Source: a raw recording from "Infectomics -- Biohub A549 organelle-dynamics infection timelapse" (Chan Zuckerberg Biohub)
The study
Live A549 human lung adenocarcinoma cells carrying fluorescent reporters were imaged over time on Mantis, a combined label-free and light-sheet microscope, in three conditions: uninfected, dengue virus (MOI 5) and Zika virus (MOI 5), with 81 fields per condition.

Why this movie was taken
It is one field of the uninfected control (well B2, no virus or vehicle added), for comparison with the infected wells. It was not selected for any event and may be uneventful. Left panel: fluorescence, green = CAAX-mScarlet (plasma membrane), magenta = H2B-IFP (nucleus). Right panel: label-free phase of the same field, one plane. No channel reports infection. 11 frames, 120 min apart, from 5 h to 25 h after the other wells were infected (taking the archive's 'hours post perturbation' as the first frame); 0.260 µm per pixel. Fluorescence is a projection that may not span the cells' whole depth, shown with gamma 0.7 and fixed contrast; the brightest parts can saturate. Bleaching, drift and focus were not corrected. Fields of one well may overlap, so they are not independent replicates.

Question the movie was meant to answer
How do the shape, arrangement, number and nuclei of uninfected A549 cells behave over these 20 h, as a baseline for the infected wells?

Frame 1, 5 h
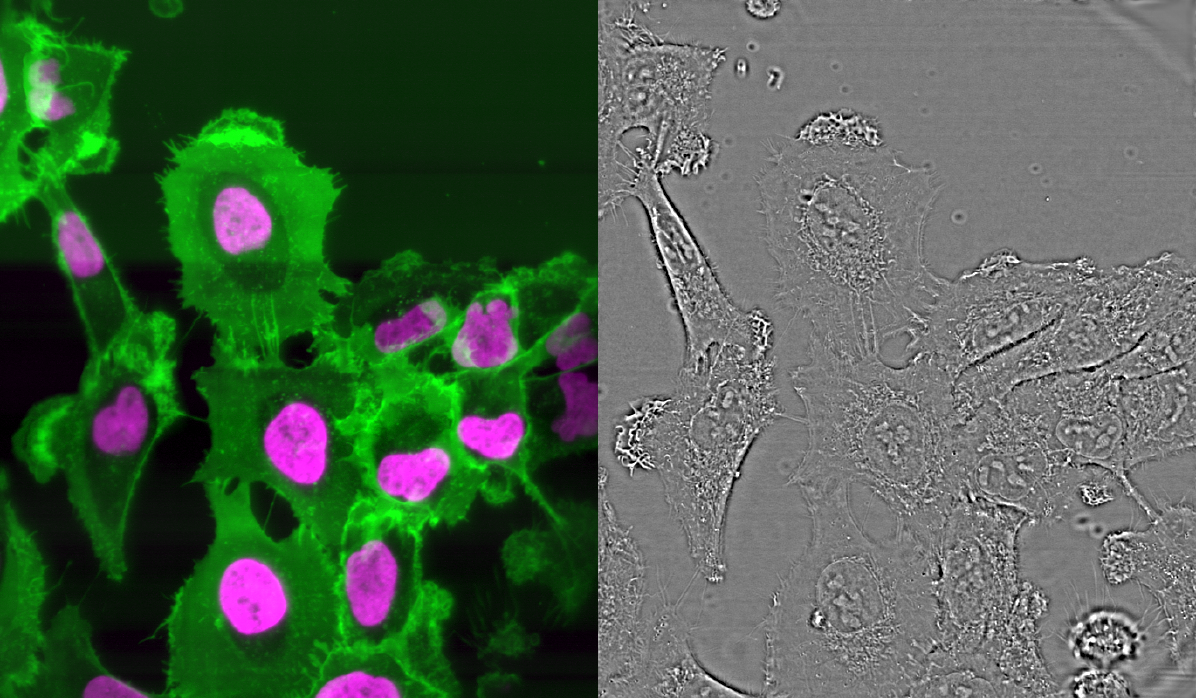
These uninfected A549 cells, a line from a human lung adenocarcinoma, form a loose, subconfluent epithelial patch with open substrate around it. CAAX-mScarlet is tethered to the inner face of the plasma membrane by its lipid tail, so it reports cell outline, ruffles and protrusions; H2B-IFP sits in chromatin and reports nuclear shape and division. A549 cells typically keep cycling and migrate by actin-driven protrusion while holding fairly weak contacts. The movie asks how much shape change, movement, division and death occurs without virus, so that infected wells can be judged against it.

At 5 h nearly all the cells are well attached and in interphase: chromatin is decondensed, with dark gaps that match nucleoli in phase. The large cell at the upper free edge has thrown up a thick ruffle facing open space, while thin membrane strands run from its rear toward the cell below, probably retraction fibres, suggesting it is moving outward. To the left, a spindle-shaped cell stretches between neighbours, and the tapered cell below it ruffles at its side. Several nuclei in the crowded group are indented or lobed, so irregular nuclei already belong to the baseline. Near the lower right, two rounded, refractile bodies touch, one cut by the field edge, and fine strands radiate from one onto the substrate. Tethered twin bodies suggest a cell finishing mitosis; death is possible, because almost no H2B lies within the imaged depth.

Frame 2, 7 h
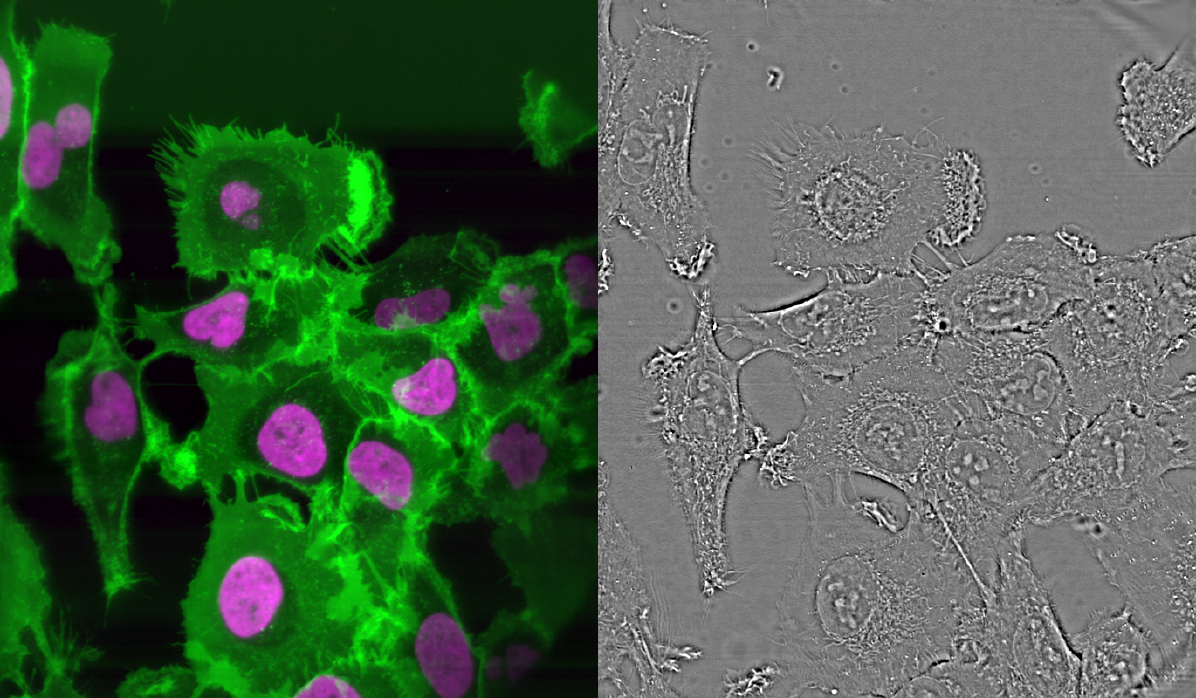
The uninfected cells repolarise and exchange neighbours within two hours, so a front on one side does not commit a cell to that heading. The large free-edge cell has replaced its upper ruffle with a thick, folded one on its right. Fine spikes, probably retraction fibres, fringe its opposite side, as expected if Rac-driven actin assembly has moved to a new front.

A cell now sits between it and the central cell. The nearby spindle-shaped cell has left its former place, and the newcomer's process points back that way, so it probably squeezed in, though the gap in time leaves identity open. Gap-filling of this sort suits weak, remodelling contacts.

The free-edge cell's H2B looks smaller and fragmented, but phase still shows a broad nuclear region, so incomplete depth coverage is likelier than nuclear collapse. No mitotic figure is visible. The two touching rounded bodies at lower right are gone, and spread cells lie there, one with a faint, decondensed nucleus and visible nucleoli close to their former position. This favours a completed division over death, although the second daughter cannot be identified.

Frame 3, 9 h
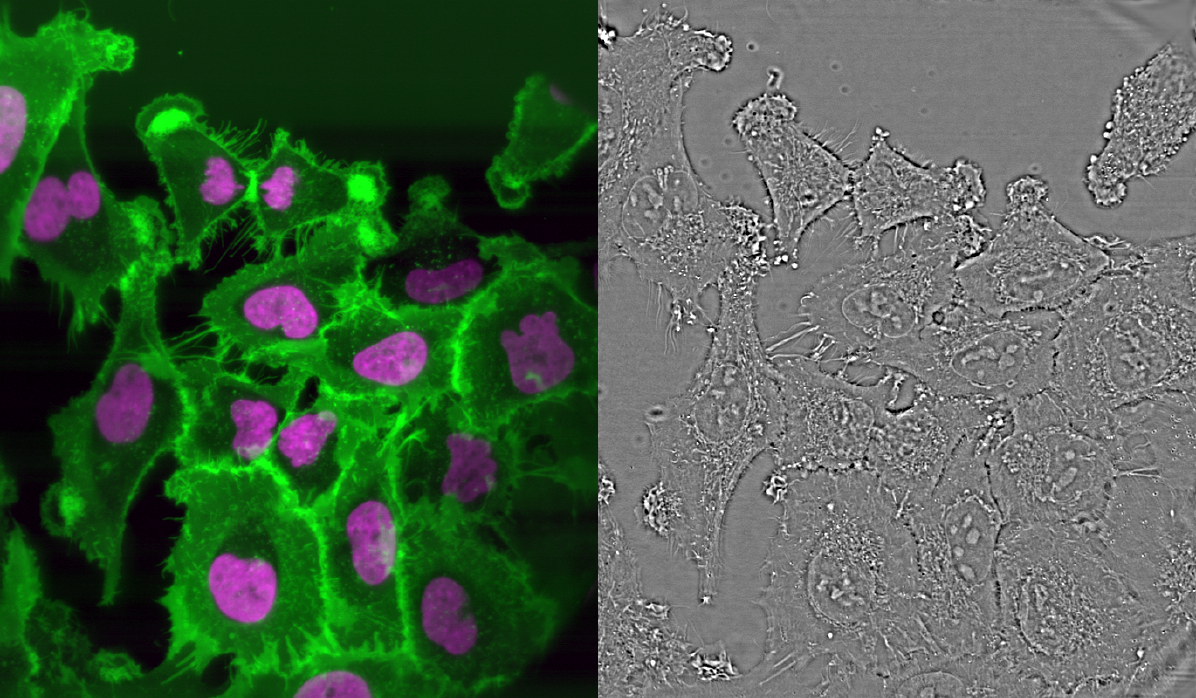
Two uninfected cells have almost certainly divided since 7 h, the first divisions here that link a recognisable mother to two daughters. The large free-edge cell has been replaced by two smaller cells that touch at a narrow, CAAX-rich point, probably the remains of the cytokinetic bridge. Their ruffles lie at opposite outer ends, as expected when sisters respread and pull apart. Their nuclei each draw out a small H2B point toward that contact, which may mean chromatin is still caught between them. The central cell's single large nucleus has likewise given way to two small, lobed nuclei in adjoining cells, each about half its projected area, fitting early G1 nuclei that have not yet fully expanded. Mitosis itself fell between frames, so the pairings rest on position and size. All four nuclei are already decondensed and the cells flattened, so rounding, division and respreading fit within two hours.

The free-edge cell's division also argues that its fragmented H2B at 7 h was not nuclear collapse. Below that pair, the cell with the indented nucleus has drawn in its leftward process, leaving strands, probably retraction fibres, toward the tapered cell at the left, which now abuts one central daughter.

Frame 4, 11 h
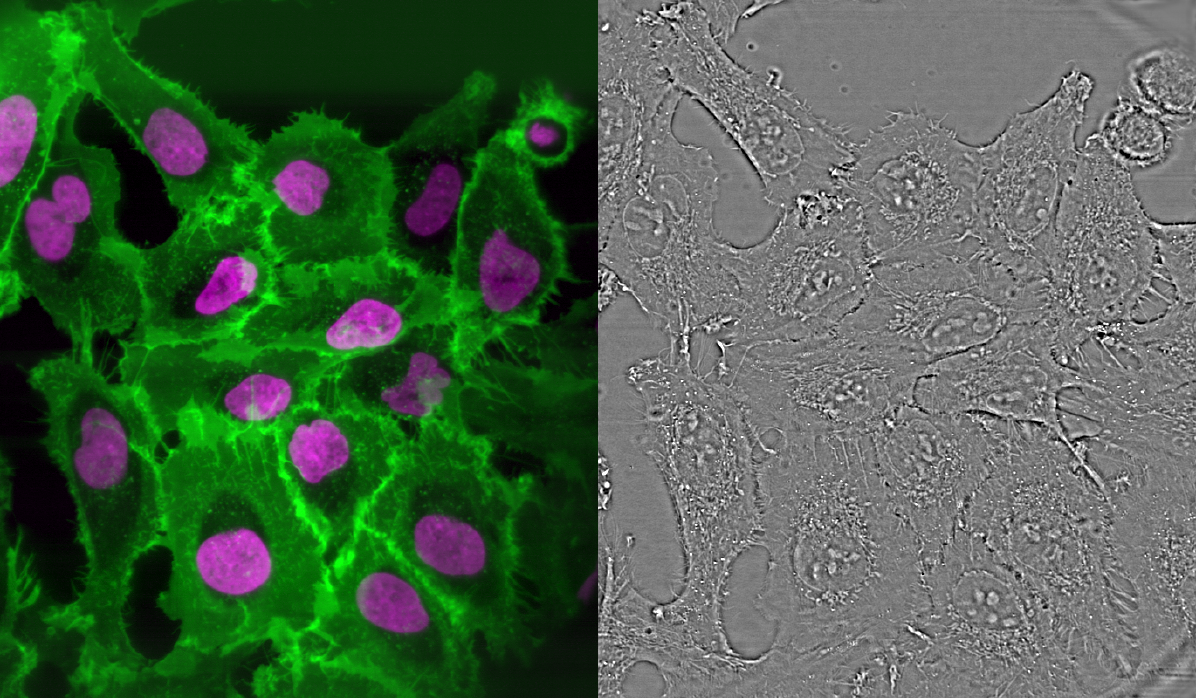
The uninfected cells spread and close up the sheet as the 9 h daughters grow into early G1, but both sister pairs remain joined by chromatin. A thin H2B thread about 18 µm long runs between the free-edge sisters' nuclei, and a short one links the central daughters. These are probably chromatin bridges, left when sister chromosomes failed to separate fully; in other human cells such bridges commonly survive cytokinesis and last hours into interphase (PMC7347108).

The central daughters otherwise have larger, smoother nuclei, the expected re-expansion as nuclear import and decondensation continue. The free-edge sisters have also enlarged their nuclei and lost their thick ruffles. One has flattened broadly, and the other has stretched toward the upper-left group, about doubling the distance between their nuclei. Neighbours have covered much of the gap between the central group and the left cells. The tapered cell at the left has shortened and broadened, leaving strands, probably retraction fibres, toward its upper neighbour.

At the upper-right edge, the isolated, spread cell has apparently become two touching round bodies in phase, one with small, compact H2B and the other with only a faint fleck. Late mitosis before respreading is likeliest; death is possible.

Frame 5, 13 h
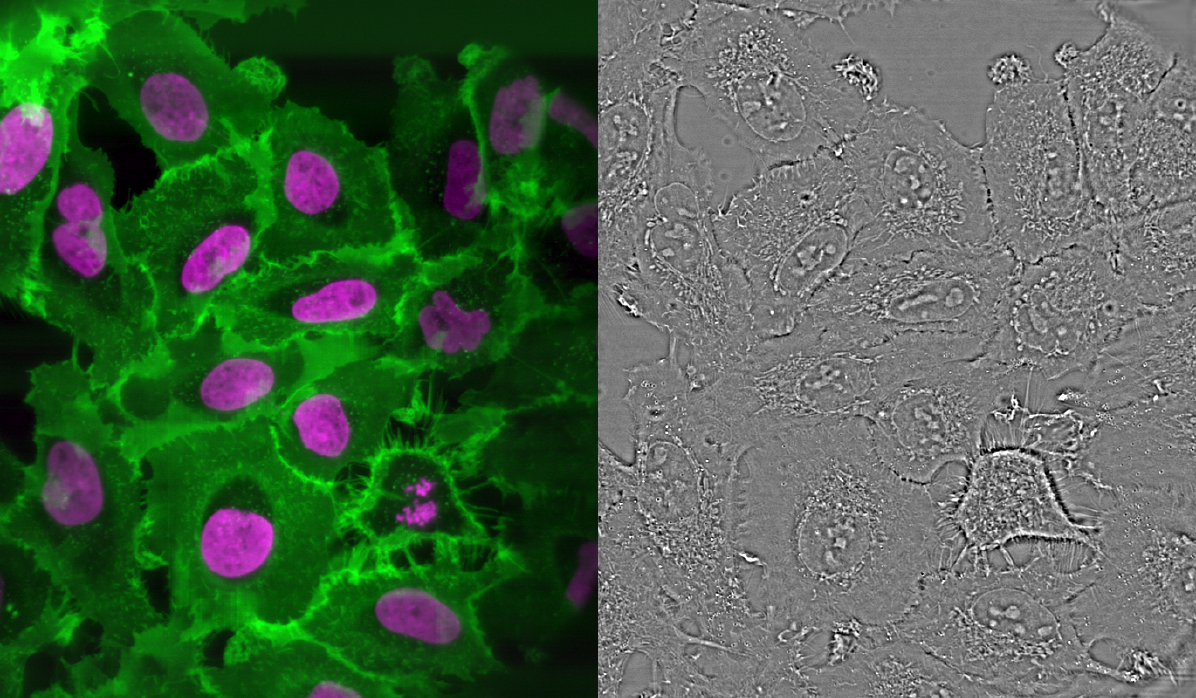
An uninfected cell in the lower right is probably in mitosis, the first seen here with condensed chromosomes. It has drawn in its margins but stays tethered by dense, probable retraction fibres. In phase it is thick, without visible nucleoli or nuclear outline, and its H2B has become two small, ragged clumps with finger-like edges. This fits prometaphase, or possibly early anaphase: chromosomes condense and the envelope breaks down as focal adhesions disassemble and cortical tension rises. The clumps look incomplete, perhaps because the projection misses part of the rounded cell. Early apoptosis remains possible, but I see no blebbing.

Both 9 h sister pairs are still linked by H2B threads. The free-edge pair's has stretched to about 24 µm as the cells moved apart, so migration now loads the bridge.

At the upper-right edge, the two round bodies are gone and spread cells with decondensed nuclei occupy the area. That favours division over death, although neighbours also moved.

Elsewhere, the central daughters' nuclei are smoother, consistent with G1 expansion. The sister that had stretched toward the upper-left group has broadened, with a thick ruffle at its free edge. The lobed and bilobed nuclei persist, so these shapes can last for hours without infection.

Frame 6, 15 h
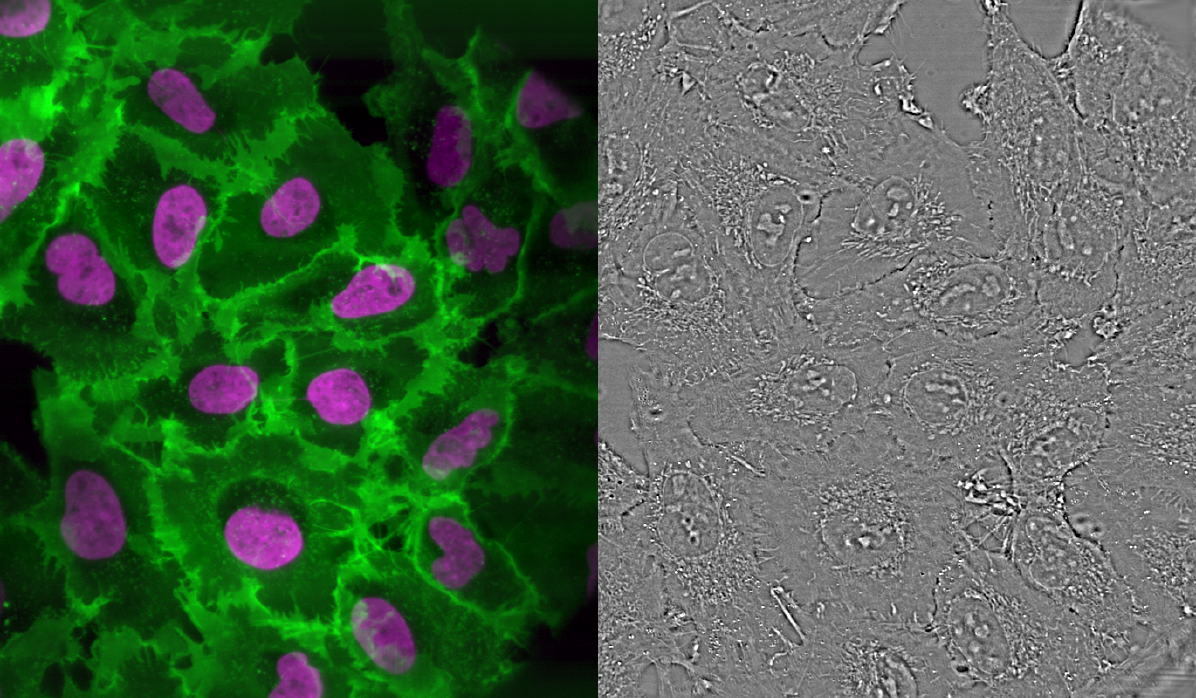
The probable mitotic cell has almost certainly divided within two hours, the first seen here to go from condensed chromosomes to two daughters. Two flattened cells now lie beside its former position, each with one decondensed nucleus, one elongated and one indented. Dense strands remain at the old adhesion site, probably retraction fibres left as the daughters respread. This argues strongly against apoptosis, although cytokinesis fell between frames.

The upper cells have closed the bare gap between the upper-left cells, probably by lamellipodial spreading: the cell with the oblique nucleus has moved into it and its nucleus has turned. The bilobed nucleus to its left now has a shallower cleft, so lobing persists but remodels, perhaps with cytoskeletal load.

The two chromatin bridges now differ. Between the central daughters the H2B thread is continuous over about 13 µm. Between the free-edge sisters, H2B strands still point from each nucleus toward the other, but the middle stretch is missing, so that bridge has probably broken or thinned below detection.

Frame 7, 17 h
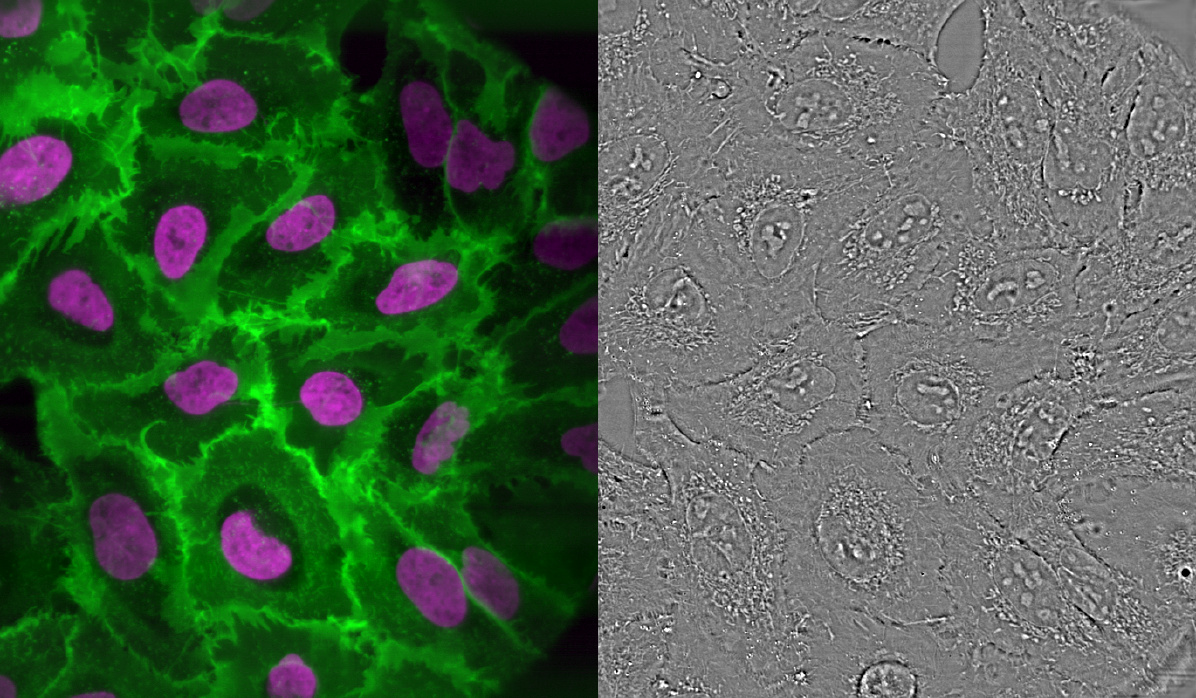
The uninfected sheet closes as its cells spread into their remaining gaps. The upper cell has broadened toward the free edge and its nucleus has turned, leaving only a small oval of bare substrate there, and the gap at the right of the central group has closed; under 1% of the field is now bare, against nearly 30% at 5 h. The left cell's bilobed nucleus is now nearly smooth, a further sign of remodelling, though its H2B area has also shrunk by about a quarter, so part may lie outside the imaged depth.

The chromatin bridge between the two central nuclei persists as a continuous H2B thread through their CAAX-rich contact, now about 16 µm long, and a dense knot lies at the contact in phase, possibly a midbody remnant. The bridge has outlasted nuclear re-expansion without visible harm. The free-edge sisters show only short H2B stubs, as expected of a broken or very thin bridge.

In the lower right, the strands at the mitotic site have cleared, probably by retraction, and two nuclei now lie side by side across a membrane boundary.

The large lower-central cell has lost H2B from one side, though phase shows no matching loss, so incomplete depth coverage is likelier than damage. At the bottom edge, a sharply outlined round body around the nucleus may be early mitotic rounding.

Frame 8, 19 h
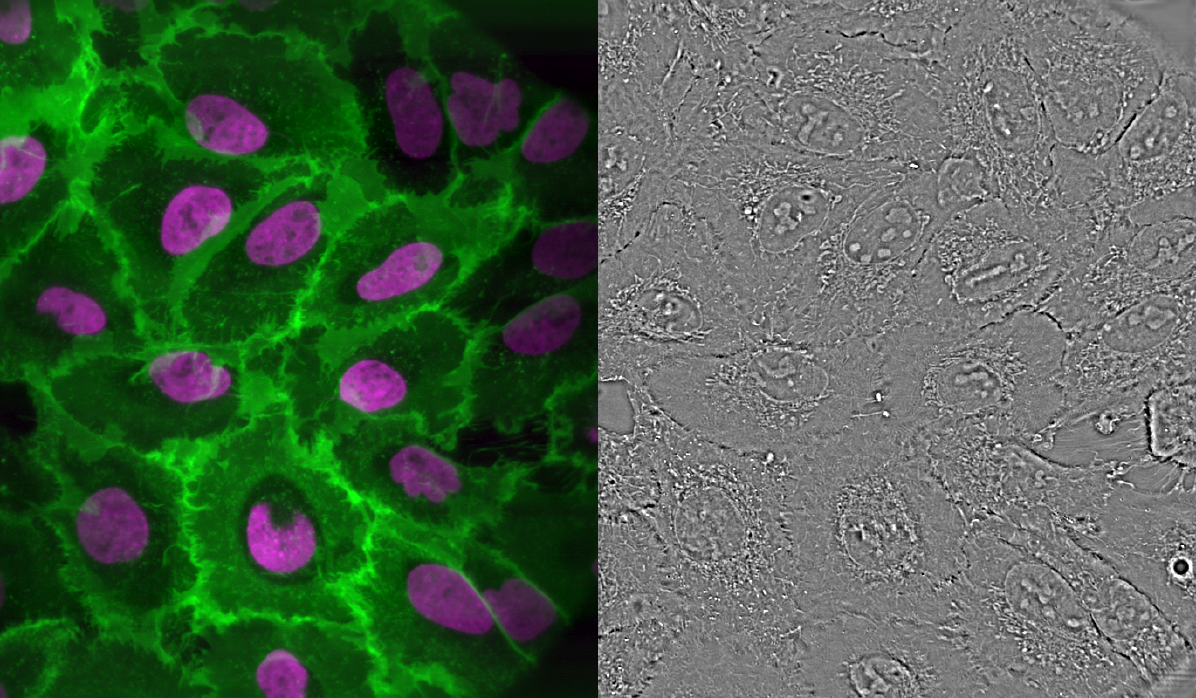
An uninfected cell at the right edge is probably entering mitosis. It has drawn into a thick, refractile body, leaving fine strands, probably retraction fibres, across newly bare substrate. Rising cortical tension and focal-adhesion loss would explain this, but the cell is cut by the field edge and shows only a speck of H2B, so detachment or death stays possible. Rounding thus reopens the sheet locally while the upper cells close their last oval gap.

The two central nuclei have moved apart and their chromatin bridge has lengthened with them. The H2B thread now spans about 30 µm, nearly double its length two hours earlier, and is dimmer, as expected if the same chromatin is drawn out thinner. It crosses the contact beside the dense knot seen in phase. The bridge therefore stretches rather than snaps as the cells migrate.

The left cell's smoothed nucleus is indented again, but its H2B area has fallen further, so partial depth coverage may exaggerate the change. The lower-central cell's H2B gap has become a notch with a blurred rather than sharp edge, which fits chromatin leaving the imaged depth better than a real indentation.

The bottom-edge cell has lost its sharp outline yet keeps one uncondensed nucleus, weakening my mitotic-rounding suggestion.

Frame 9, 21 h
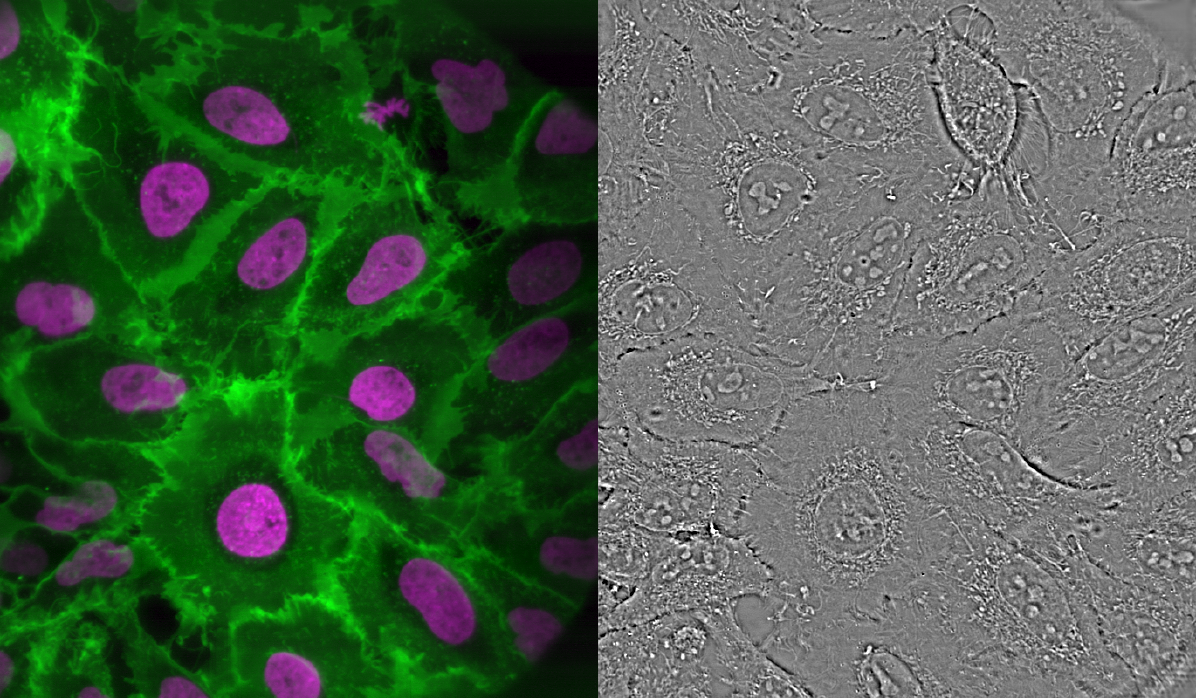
An uninfected upper-right cell has entered mitosis, the clearest mitotic figure so far. Its elongated interphase nucleus has become a small, ragged, compact H2B mass, and in phase the cell is thick and spindle-shaped with no nuclear outline or nucleoli. This fits prometaphase or metaphase, with the cortex contracting as focal adhesions disassemble; fine retraction fibres still tether it across small reopened gaps.

The large lower-left cell has probably divided since 19 h: two smaller, decondensed nuclei lie in adjoining cells near its former position, beside a new bare gap. The round body at the right edge is gone, and spread cells with two newly visible nuclei occupy that region. This favours mitosis over death, though cells could have entered from outside the field.

The lower-central nucleus is now round with complete H2B, so its earlier notch was probably incomplete depth coverage. The two bridged central nuclei have separated further. Faint, patchy H2B still traces a line across most of the roughly 41 µm between them, so their chromatin bridge is probably intact but thinner, dimming as it is drawn out.

